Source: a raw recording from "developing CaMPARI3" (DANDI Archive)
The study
CaMPARI is a fluorescent calcium sensor that violet light converts permanently from green to red while calcium is high. Its fluorescence also dims reversibly on binding calcium. To develop CaMPARI3, CaMPARI1 and candidate variants were expressed in mice with viral vectors and compared by two-photon imaging of living visual cortex.

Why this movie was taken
To record CaMPARI1 variant 17 during visual stimulation (type and timing not stored). Mouse phpV17-2, P60, sex unknown; retro-orbital PHP.N-capsid virus; 950 nm excitation; 120 µm deep by the recording's name. Left: fluorescence (active neurons should darken). Right: same area, dimming below each pixel's 85th percentile in this clip, in noise units, 1 (black) to 10 (white). Clip 0 to 59.6 s, 150 frames, 0.4 s apart, each averaging 12 raw frames (30 Hz); raw frames 7592-9391 of 9640. Crop 172x172 of 512x512 px, enlarged 2-fold; scale not recorded. Crop and excerpt were chosen using the authors' traces, not at random. Smoothed in time (0.40 s) and space (1 raw px left, 3 right); no motion or bleaching correction stated. Faint flickering mottle is noise; movement, bleaching, stray light or vessel shadows can also show.

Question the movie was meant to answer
Does the sensor's fluorescence change locally during this period, and if so where, when and for how long?

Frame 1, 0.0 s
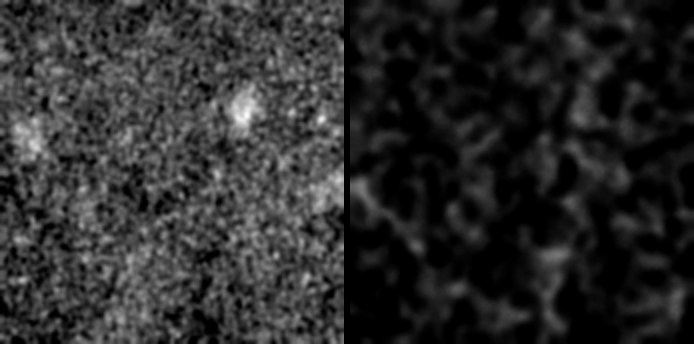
This is the living visual cortex of a mouse, about 120 µm deep, probably upper layer 2/3, where neuronal cell bodies sit in a dense mesh of dendrites, axons, glia and capillaries. Virus delivered through the blood has made cells express variant 17 of CaMPARI1. When a neuron fires, voltage-gated channels admit calcium, which binds the sensor's calmodulin; the resulting shape change disturbs the chromophore and dims it. Pumps and exchangers then clear the calcium and fluorescence returns. An active cell should therefore darken, usually faster than it recovers, and the experiment asks whether visual stimulation drives such dips here.

At this moment most of the tissue looks quiet. Two compact patches, probably cell bodies, stand out above a grainy background that likely comes from neuropil, and a weaker patch lies at the edge of the field. Their brightness fits calcium-poor sensor at rest, but it also depends on expression level, so one frame cannot establish resting calcium. The dimming map holds only weak, irregular mottle, including in the enlarged region, where no compact, cell-shaped signal rises clearly above noise. Neurons too dim to see now could still reveal themselves later by darkening.

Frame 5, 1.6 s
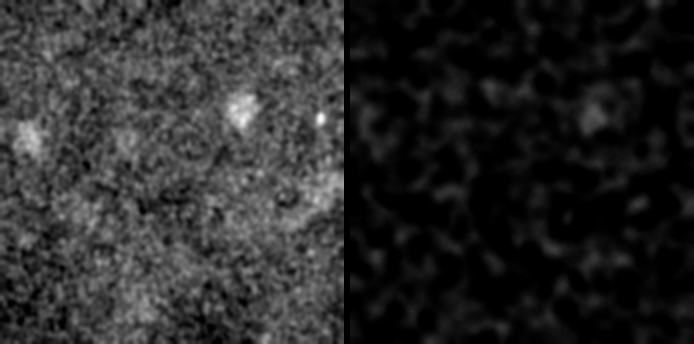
The cortex changes little over these 1.6 s, and no neuron begins a clear burst of calcium entry, but the brighter cell sits in a weakly dimmed state. Its fluorescence drifts up and then back by about 2%, while a compact, soma-sized patch over it becomes distinct by 1.6 s, about twice as strong as any patch of that size away from the two somata. The map scores each place against its own bright level in this clip, so the patch means that this soma is below its usual brightness. Calcium left from earlier firing, now being pumped out, would do this; so would blood above the cell absorbing light or a slight depth offset, and without the preceding seconds these cannot be separated.

Elsewhere the initial mottle fades, including a patch below this cell where no cell body is evident. The neuropil brightens by about 1% in the first 0.8 s, so a small real recovery probably adds to the settling noise. The left cell stays steady within about 1%. A small spot beside the brighter cell, near the field edge, becomes brighter; it may be a cut-through process or an autofluorescent granule, and brightening is opposite to a calcium rise.

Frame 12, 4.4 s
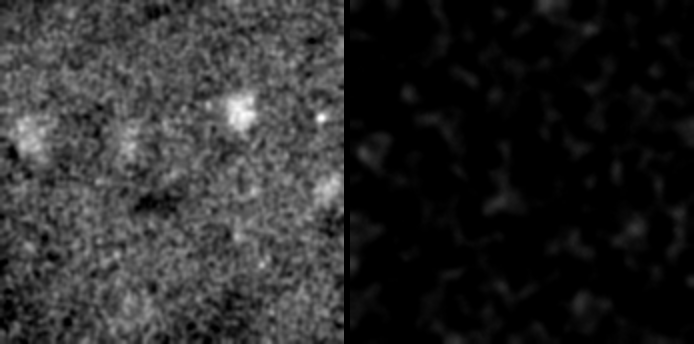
The brighter cell slowly regains fluorescence between 2.0 and 4.4 s, as a soma emptying itself of calcium would, and no neuron begins a new dip. It gains about 4%, and its soma-sized patch declines step by step, still just visible at 3.2 s and lost in the background by 4.0 s. The neuropil brightens too, by nearly 1%, so part of this recovery may be shared, for instance if vessels above were narrowing and absorbing less light.

The left cell shows a faint patch at 2.4 to 2.8 s while its fluorescence changes by only 1 to 2%, too little to call activity. The faint patch between the two cells becomes clearer, and is probably another dim or out-of-focus soma. The dark streak, perhaps a capillary lumen free of sensor, is darkest at 4.4 s, which may reflect a change in its diameter or blood flow. The outlines of these dim structures vary from frame to frame about as much as the grain allows, and the field stays aligned to well under one recorded pixel, so a shift in tissue depth is not established here.

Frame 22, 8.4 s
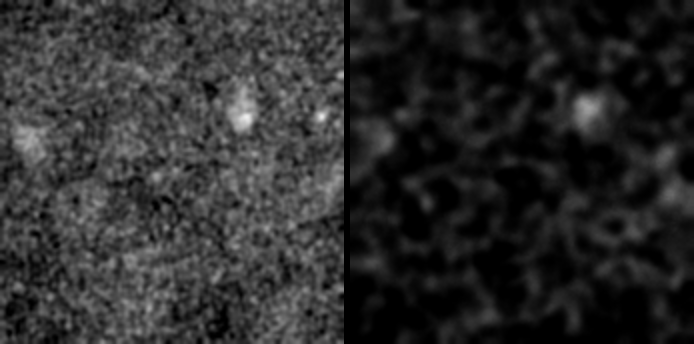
The tissue brightens slightly until 7.2 s, then dims almost everywhere within a second, and the brighter cell dims far more than its surroundings. By 8.4 s this soma has lost about 11% of its fluorescence, the left cell about 8% and the neuropil about 3%. All three begin falling together, just before 8 s.

A stimulus-driven volley could do this, with calcium entering many somata, dendrites and axons at once and most strongly in the brighter cell. More blood overhead, absorbing light, could lower the whole field, and in other mouse cortex even calcium-insensitive GFP dims when gratings appear (PMC12119086). A shared proportional loss cannot explain the brighter cell's excess, however: an equal 3% would take only about a quarter of what it lost.

The small bright spot falls by about 5%, close to its usual flicker, while the field stays aligned, so a large shift is unlikely. The brighter cell does lose more from its upper part, which leaves room for a slight change in optical section on top of a calcium rise.

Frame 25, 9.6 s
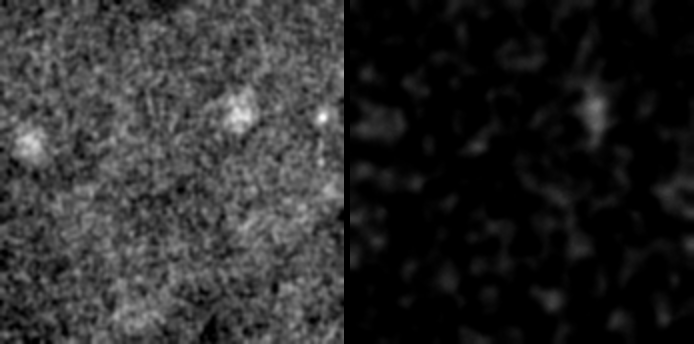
The brighter cell's dimming peaks at 8.8 s and then declines, outlasting the loss in the tissue around it, which favours a calcium rise in this soma. At the peak it has lost about 13% of its 7.2 s fluorescence, and its patch is more than twice as strong as any away from the two somata. By 9.6 s the neuropil has recovered about half of its loss, whereas this cell has regained only about a quarter. The left cell, already recovering at 8.8 s, is about halfway back.

A short burst of firing could load this soma with calcium, after which pumps and exchangers empty it over a few seconds and the sensor regains fluorescence. A change in light reaching the whole field would recover together, so the lag is the informative part.

The patch at the field edge also stays dimmed, so persistence is not unique to this cell. A thin beaded process, perhaps an axon or dendrite, appears below the small bright spot. The remaining dimming is narrow and elongated by 9.6 s, so a slight change in optical section may still contribute. A calcium response is now the more likely reading, though unproven.

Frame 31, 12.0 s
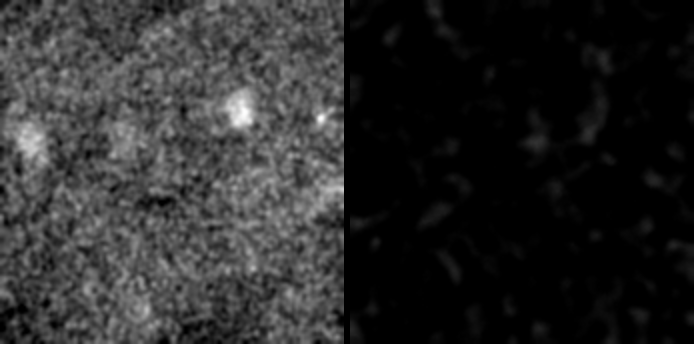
The brighter cell completes its recovery by about 12.0 s, but in two stages. Its fluorescence rises to 10.0 s, sags by about 2% to 10.8 s as a compact, soma-sized patch returns, then climbs again until only a thin crescent of dimming remains. Renewed calcium entry followed by pumping and exchange would do this, perhaps a second, smaller burst within the same episode. The compact shape fits a soma, and the neuropil keeps brightening slightly through the sag, so light loss over the whole field is not its cause.

The left cell falls slightly too, by about 1% around 10.8 s, and its weak dimming is gone by 12.0 s. The middle patch, probably a dim soma, becomes clearer as the tissue recovers. The small bright spot is dim at 10.4 s and bright again by 11.2 s, and gains a short oblique extension around 10.8 s, so a brief local change in section remains possible; the field itself stays aligned. The second dip is small enough that activity is plausible rather than shown.

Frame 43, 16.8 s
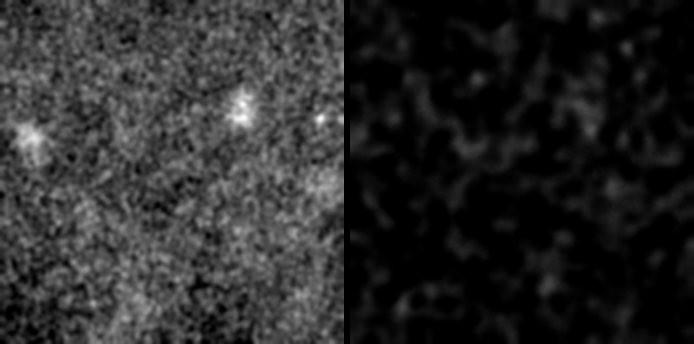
The tissue passes through its brightest, least-dimmed state so far at about 14.0 to 14.4 s, then loses fluorescence broadly, and the brighter cell again loses the most. From 12.0 to 14.4 s this soma gains about 7% while the dimming map empties across the field, as expected once calcium has been cleared and more of the sensor is in its bright, calcium-free form.

The neuropil begins to fall soon after 14.4 s and has lost about 3% by 16.8 s, a slower decline than the one near 8 s. The brighter cell drops mainly between 16.0 and 16.8 s, by about 6%, and its soma-sized patch now rises above those elsewhere, though only modestly. The left cell has drifted down by about 4% since 14.4 s with little sign in the map.

Weak calcium entry distributed through axons and dendrites, with a stronger rise in this soma, would fit. A slow decline of the whole field also suits more blood absorbing light overhead. The small bright spot persists and the field stays aligned, so lateral movement is not the cause. What follows in the brighter cell is the useful test.

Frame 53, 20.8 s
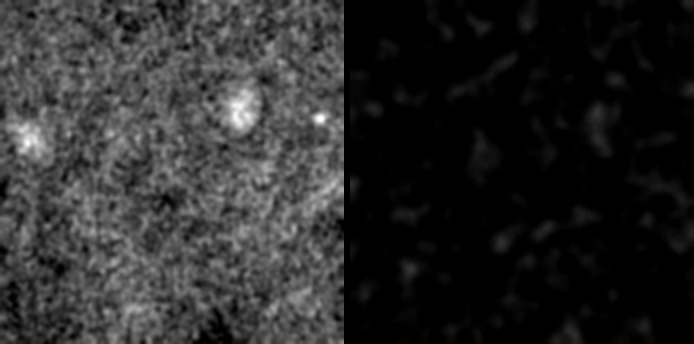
The brighter cell now dims clearly more than the tissue around it, which makes a small calcium response more plausible. Its patch is strongest at 17.2 to 17.6 s, about twice any patch of that size away from the two somata, when the soma has lost about 7% since 16.0 s and the neuropil about 1%. The left cell shows only a brief, weaker patch at 17.2 s. The neuropil stays low and nearly flat until about 20 s, so the brighter cell does not stand out because its surroundings recovered; it dips below them.

The soma then regains a little fluorescence to 18.4 s, dips again to a second patch at 19.6 to 20.0 s, and recovers by 20.8 s. The second patch is again about twice any away from the somata. Two modest bursts during one episode, each followed by calcium extrusion, could do this. The small bright spot is unusually bright during the second dip and the field is aligned, which argues against lost light or a large shift. The second patch lies slightly toward the cell's spot-facing side, so a small change in section may contribute, and activity remains unproven.

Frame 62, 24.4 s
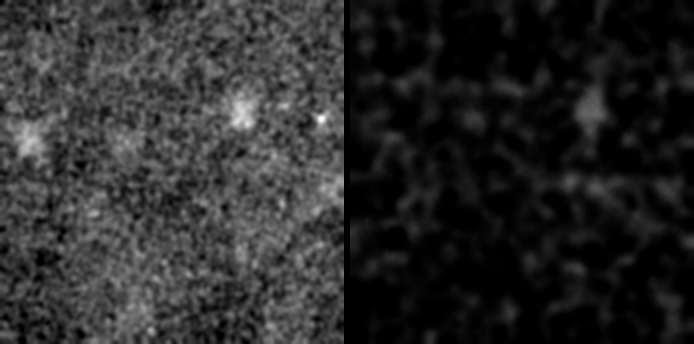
The cortex loses fluorescence broadly for a third time, and the brighter cell again dims most. Until 23.2 s the tissue recovers: this soma becomes compact and very bright while the dimming map empties, as expected once calcium is cleared. By 24.0 s faint dimming spreads through the neuropil, and at 24.4 s a soma-sized patch emerges at the brighter cell, now about 9% below its 23.2 s level against about 2% for the neuropil. The left cell falls by about 6%, with only a weak patch of its own.

The broad losses near 8.4, 17 and now 24.4 s are about 8 s apart. A published comparison of CaMPARI1 and CaMPARI2 in mouse visual cortex, also at 950 nm and 30 frames per second, showed gratings for 4 s with 4 or 8 s of grey between them (PMC9871923); the shorter version repeats every 8 s. A repeated stimulus therefore probably sets this rhythm. It could act through calcium in neuropil and soma, or through blood flow, since calcium-insensitive GFP also dims to gratings (PMC12119086). The small bright spot holds its brightness, so a large uniform light loss is unlikely. The brighter cell's excess is the part that blood flow explains least well.

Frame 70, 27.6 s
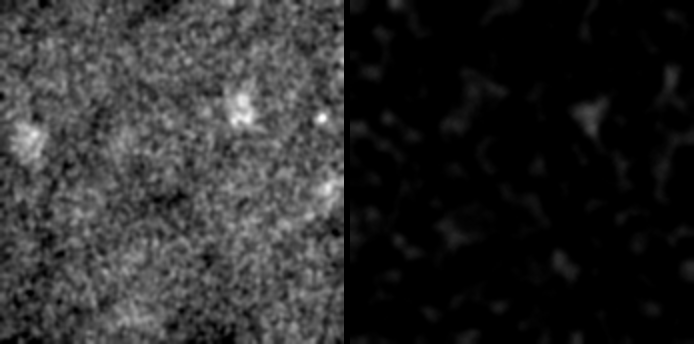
The brighter cell now gives the strongest evidence so far for a calcium response in a single neuron. Its dimming grows from 24.4 to 25.2 s and holds to 25.6 s, nearing the top of the map's range, as the soma falls about 14% below its 22.8 s level. A burst of firing probably opened voltage-gated channels and loaded this soma with calcium, so that more of the sensor was held in its dim, calcium-bound form. The neuropil dims over the same time, but by under 3%, so the response rides on a shared loss rather than occurring alone.

The soma recovers about half its loss by 27.6 s, some 2 s after the trough, which fits pumps and exchangers clearing calcium. Its core dims more than its rim, leaving a faint disc; a slight change in section could add to this, although the small bright spot stays bright and the field stays aligned.

The left cell responds too, but later. It falls about 9% to a trough at 26.0 to 26.4 s, when a distinct patch covers it, and has largely recovered by 27.6 s. A delayed, smaller calcium rise in a second neuron would look like this.

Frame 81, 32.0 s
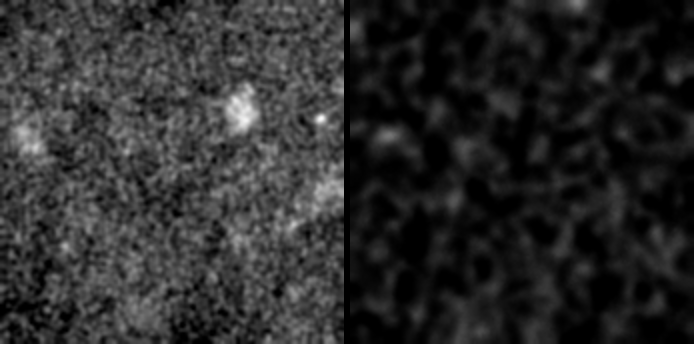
The cortex loses fluorescence broadly again by 32.0 s, about 8 s after the last loss, so the rhythm holds, and this time the left cell leads. The brighter cell's earlier dimming is gone by 28.4 s, as expected once calcium has been cleared. A brief, shallow loss interrupts the recovery at about 30.0 s, when the neuropil falls by nearly 2% and this cell by about 3%; both rebound by 31.2 s. It falls between the main losses, so spontaneous activity or a passing vessel change is likelier than the regular stimulus.

From 31.2 s the neuropil falls again, by about 2%, and the brighter cell by about 5% by 32.0 s, without a patch of its own above the mottle.

The left cell has been fading since 29.2 s. By 32.0 s it is about 6% below that level and carries the clearest soma-sized patch in the field, mainly on its side facing the brighter cell. Its decline spans both losses, so sustained or repeated calcium entry is possible, and differing preferences of two neurons could explain why one leads here and the other near 25 s. The lopsided patch also allows a small local change in section.

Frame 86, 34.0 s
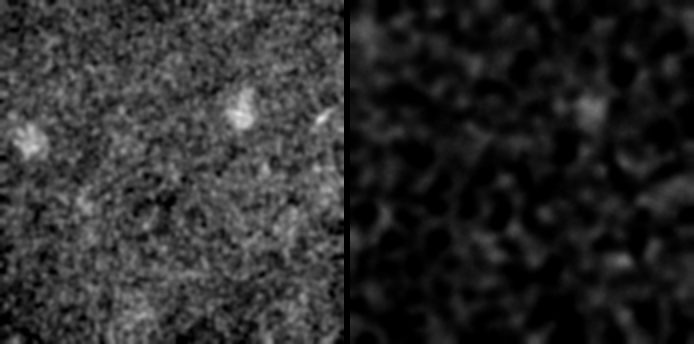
The broad loss deepens after 32.0 s, and the brighter cell falls with it rather than after it. This soma is already about 6% below its 31.2 s level by 32.4 s, stays there to 33.2 s, then sinks a further 2 to 3% by 34.0 s as a soma-sized patch forms. The neuropil is lowest at 32.4 s and remains low through 34.0 s. A weak, prolonged calcium rise in this soma would fit, building within the shared loss; it does not separate from the background as cleanly as the dip near 25 s did.

The left cell reaches its deepest dimming at 32.4 s, when its patch is the strongest in the field, then regains about half of its recent loss by 33.2 s, while the brighter cell is still falling. The two somata therefore follow different courses, which a shared loss of light cannot do and which independent calcium responses would.

The small bright spot stretches into a short oblique process and dims briefly around 33.6 s, so a small local change in section may add to the brighter cell's late fall. A small patch below and beyond this cell has no soma beneath it and is probably noise.

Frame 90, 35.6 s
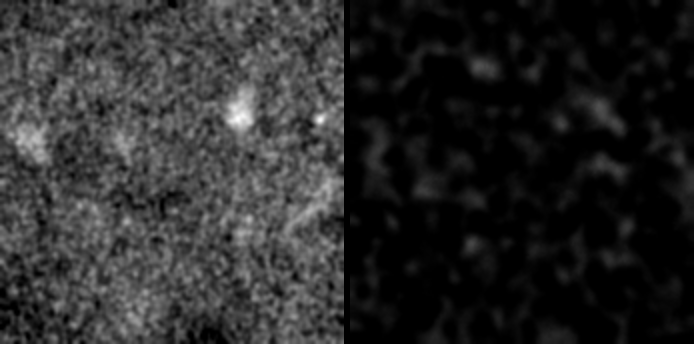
The brighter cell holds its dim state to about 35.2 s and then starts to recover, outlasting the neuropil again. Its fluorescence is nearly flat from 34.0 to 34.8 s while the neuropil regains about 1%, so from 34.4 s its patch stands well above any away from the somata. By 35.6 s the soma has regained about a third of its loss, the neuropil about four fifths. A modest calcium rise lasting about 3 s and then being pumped out would follow this course.

The shape of the recovery is less decisive. At 34.4 to 34.8 s the patch spreads past the soma on the side away from the small bright spot, with a blocky outline that video compression probably contributes to, and by 35.6 s the remaining dimming lies along the cell's flanks. A narrower cross-section would also leave dark flanks, but across a grainy soma this small the difference is weak evidence.

The left cell stays partly dimmed through 35.6 s without a distinct peak. The middle patch re-emerges as the neuropil brightens, and the patch below and beyond the brighter cell is lost by 34.8 s.

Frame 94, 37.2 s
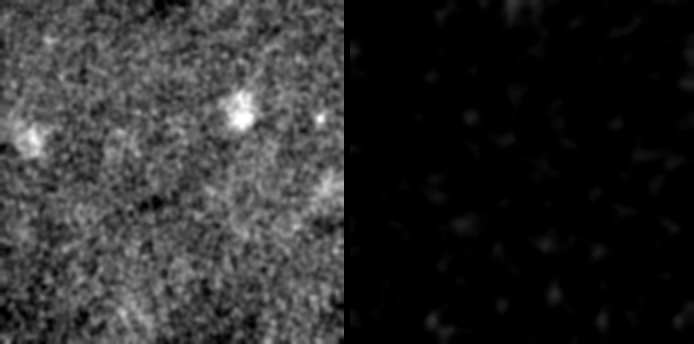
The cortex returns to its bright, least-dimmed state, and no neuron shows a calcium-driven dip. The dimming map fades step by step and is nearly empty by 36.8 s, across neuropil and somata together.

The brighter cell gains about 6% between 35.6 and 37.2 s and fills out from a narrow core into a round, intense soma, while its flank dimming disappears. Calcium extrusion returning the sensor to its bright form would do this, since a soma that regains fluorescence throughout also rises further above the grain and looks fuller; recentring in the optical section could add to it. The left cell brightens by about 5% over the same period, and the neuropil by about 1.6%. The small bright spot stays steady, so collected light did not change much.

This is the fullest recovery since the 32 s loss. If the roughly 8 s rhythm continues, the next broad loss should come near 40 s.

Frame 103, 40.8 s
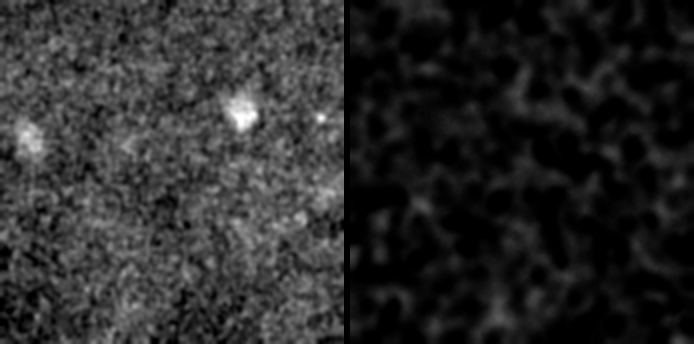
The cortex loses fluorescence broadly for a fifth time, near the predicted 40 s, and the neuropil moves before either soma. The tissue is at its brightest from 38.0 to 39.2 s, when the brighter cell reaches its highest fluorescence of the clip so far, as expected of sensor with little calcium bound. The neuropil then falls by nearly 3% from 39.2 to 40.8 s. The brighter cell fades by about 5% over the same time without a soma-shaped patch, and the left cell by about 2%. Neither therefore shows a distinct burst of calcium entry yet.

The middle patch is clearest at 39.2 s and fades as the loss develops, so this probable soma follows the same rhythm as the two brighter ones. The small bright spot does the opposite, weak until 39.6 s and brighter through 40.4 s, which argues against a uniform loss of light. It is also why a small local shift cannot be dismissed.

A stimulus-driven volley through axons and dendrites would dim the neuropil in this way; so would vessel dilation with blood absorbing light. A later, larger dip in the brighter cell would favour a calcium response there.

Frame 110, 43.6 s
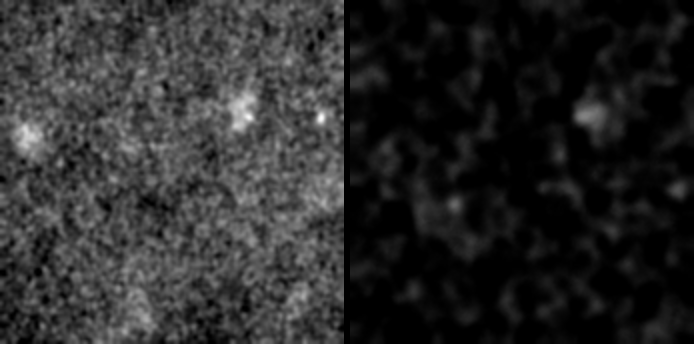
The brighter cell dims with the broad loss and then sinks further, so that a soma-sized patch stands out by 42.8 s. It is already about 9% below its 39.2 s peak at 41.6 s, when the patch is still only just visible, and it reaches a trough about 12% down at 43.2 s, two seconds after the neuropil first bottomed out. The neuropil dips a second time at 42.8 s, together with the final fall in this cell. Two successive volleys during one stimulus could do this, with calcium building up in this soma because the second arrives before pumps and exchangers have cleared the first.

The left cell falls by only about 4% and shows no distinct patch, and in the neuropil each fall is under 3%, so the excess belongs to the brighter cell. The loss is similar on its two flanks, as a calcium rise through the soma would produce.

The small bright spot nearly disappears at 41.6 s and is bright again as the dip deepens. A brief local change in section may therefore have occurred early, but it cannot account for the trough, which comes after the spot has returned.

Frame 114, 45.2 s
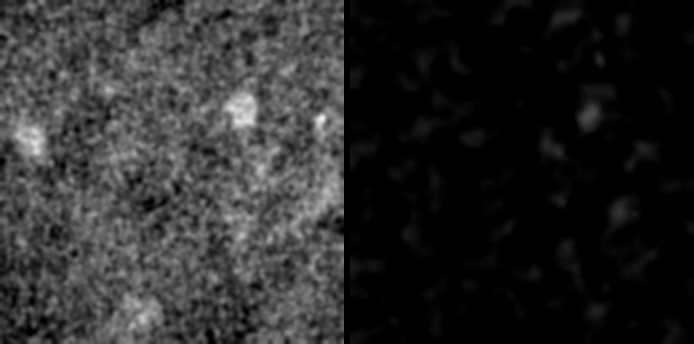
The brighter cell recovers after its 43.2 s trough at a pace that fits pumps and exchangers clearing calcium. Its dimming weakens from 44.0 s and shrinks to a small patch by 45.2 s, when it has regained about a third of its loss. The neuropil is almost fully bright by then, so this cell again recovers last.

A shared change in light or blood volume would return both together, so the lag supports calcium in this soma, emptied over a few seconds. The left cell regains about two thirds of its smaller loss by 45.2 s, also ahead of the brighter cell.

The soma looks patchy at first and fuller later, and the last dimming lies toward its lower part, which could reflect a slight change in section or simply grain in a cell that is still dim. The small bright spot weakens at 44.4 s, then recovers, and the field stays aligned to within about half a recorded pixel. A modest calcium rise is the likelier main cause, with a small contribution from movement still possible.

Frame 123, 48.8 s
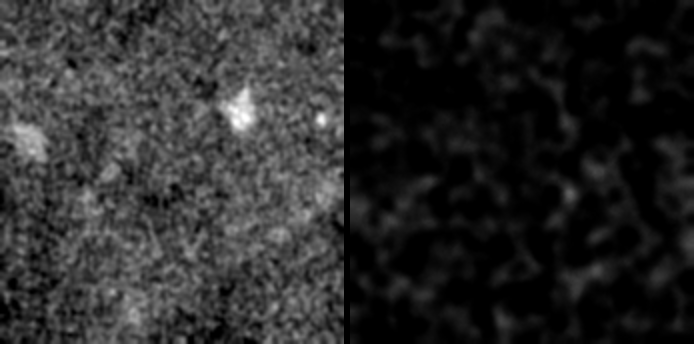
The cortex loses fluorescence broadly for a sixth time, again close to the predicted time, and the brighter cell once more does not lead. Its last trace of dimming is gone by 46.0 s, and the soma stays intense while the map remains nearly empty through 47.6 s, as expected once calcium is cleared. Faint neuropil dimming appears at 48.0 s and spreads by 48.8 s, a loss of about 2%. The brighter cell falls by about 3%, without a patch of its own, so no burst of calcium entry is evident there yet. The left cell fades by about 4% from 46.4 s, also without a distinct patch.

Six losses at roughly 8 s spacing make chance drift unlikely and fit a stimulus repeated on an 8 s cycle, as in published CaMPARI1 recordings (PMC9871923). They do not by themselves separate calcium entry into axons and dendrites from a vascular response to the same stimulus, which dims even calcium-insensitive GFP (PMC12119086). The small bright spot stays bright, arguing against a large uniform light loss. The brighter cell's next few seconds will show whether its excess dimming repeats.

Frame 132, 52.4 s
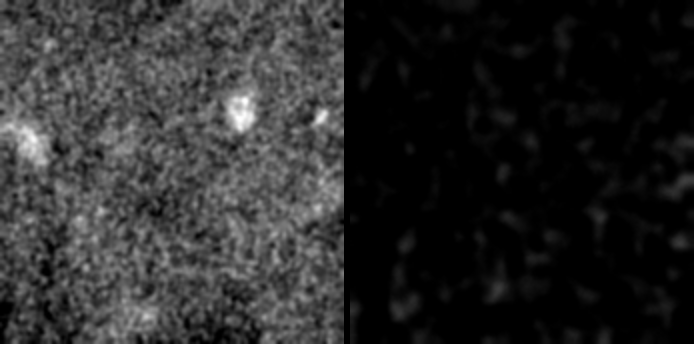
The brighter cell responds only weakly to the sixth broad loss, falling about 5% to 50.0 s and leaving little more than a trace in the dimming map. It then recovers incompletely, remaining about 3% below its earlier level at 52.4 s. A neuron can respond weakly to a stimulus it prefers less, and responses in visual cortex commonly vary from one presentation to the next, so this does not exclude stimulus-driven firing. Its darker middle at 52.0 to 52.4 s could suggest a nucleus containing less sensor, but averaged over these frames the centre is no darker than the rest of the soma, so grain is likelier.

The patch at the field edge instead gives the clearest local dimming. This appears by 49.2 to 49.6 s, widens and peaks at 51.2 s, about 8% below its 47.6 s level, and has recovered about half of that by 52.4 s, while the neuropil brightens. Its late peak, about two seconds after the neuropil trough, means that it is not simply following the shared loss. Prolonged calcium entry into a cluster of processes is possible; blood in a nearby vessel or a small local shift would also fit.

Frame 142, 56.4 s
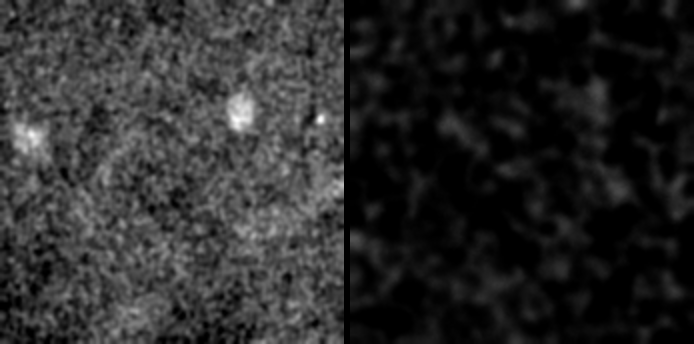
The cortex loses fluorescence broadly for a seventh time, on schedule by 56.4 s, and the brighter cell begins to fall with it. The patch at the field edge finishes recovering by about 54 s, and the dimming map is nearly empty at 54.4 s, when the brighter cell is full and intense, as expected of calcium-poor sensor. Neuropil dimming then spreads mainly between 55.6 and 56.4 s, reaching nearly 3%. The brighter cell loses about 7% by 56.4 s, clearly more, but its patch over the upper part of the soma is still within the range of the mottle. The left cell loses about 4% without a patch.

Below the left cell, a faint patch at 54.4 s looks ring-like by 55.2 s and fades by 56.4 s. It may be a dim soma cut through a sensor-poor nucleus, but grain can draw such rings, and nothing else moves with it.

Such regular spacing fits an external timer better than spontaneous vessel dilation. A timed stimulus could act through neuropil calcium or blood flow, so the rhythm alone does not establish neuronal activity.

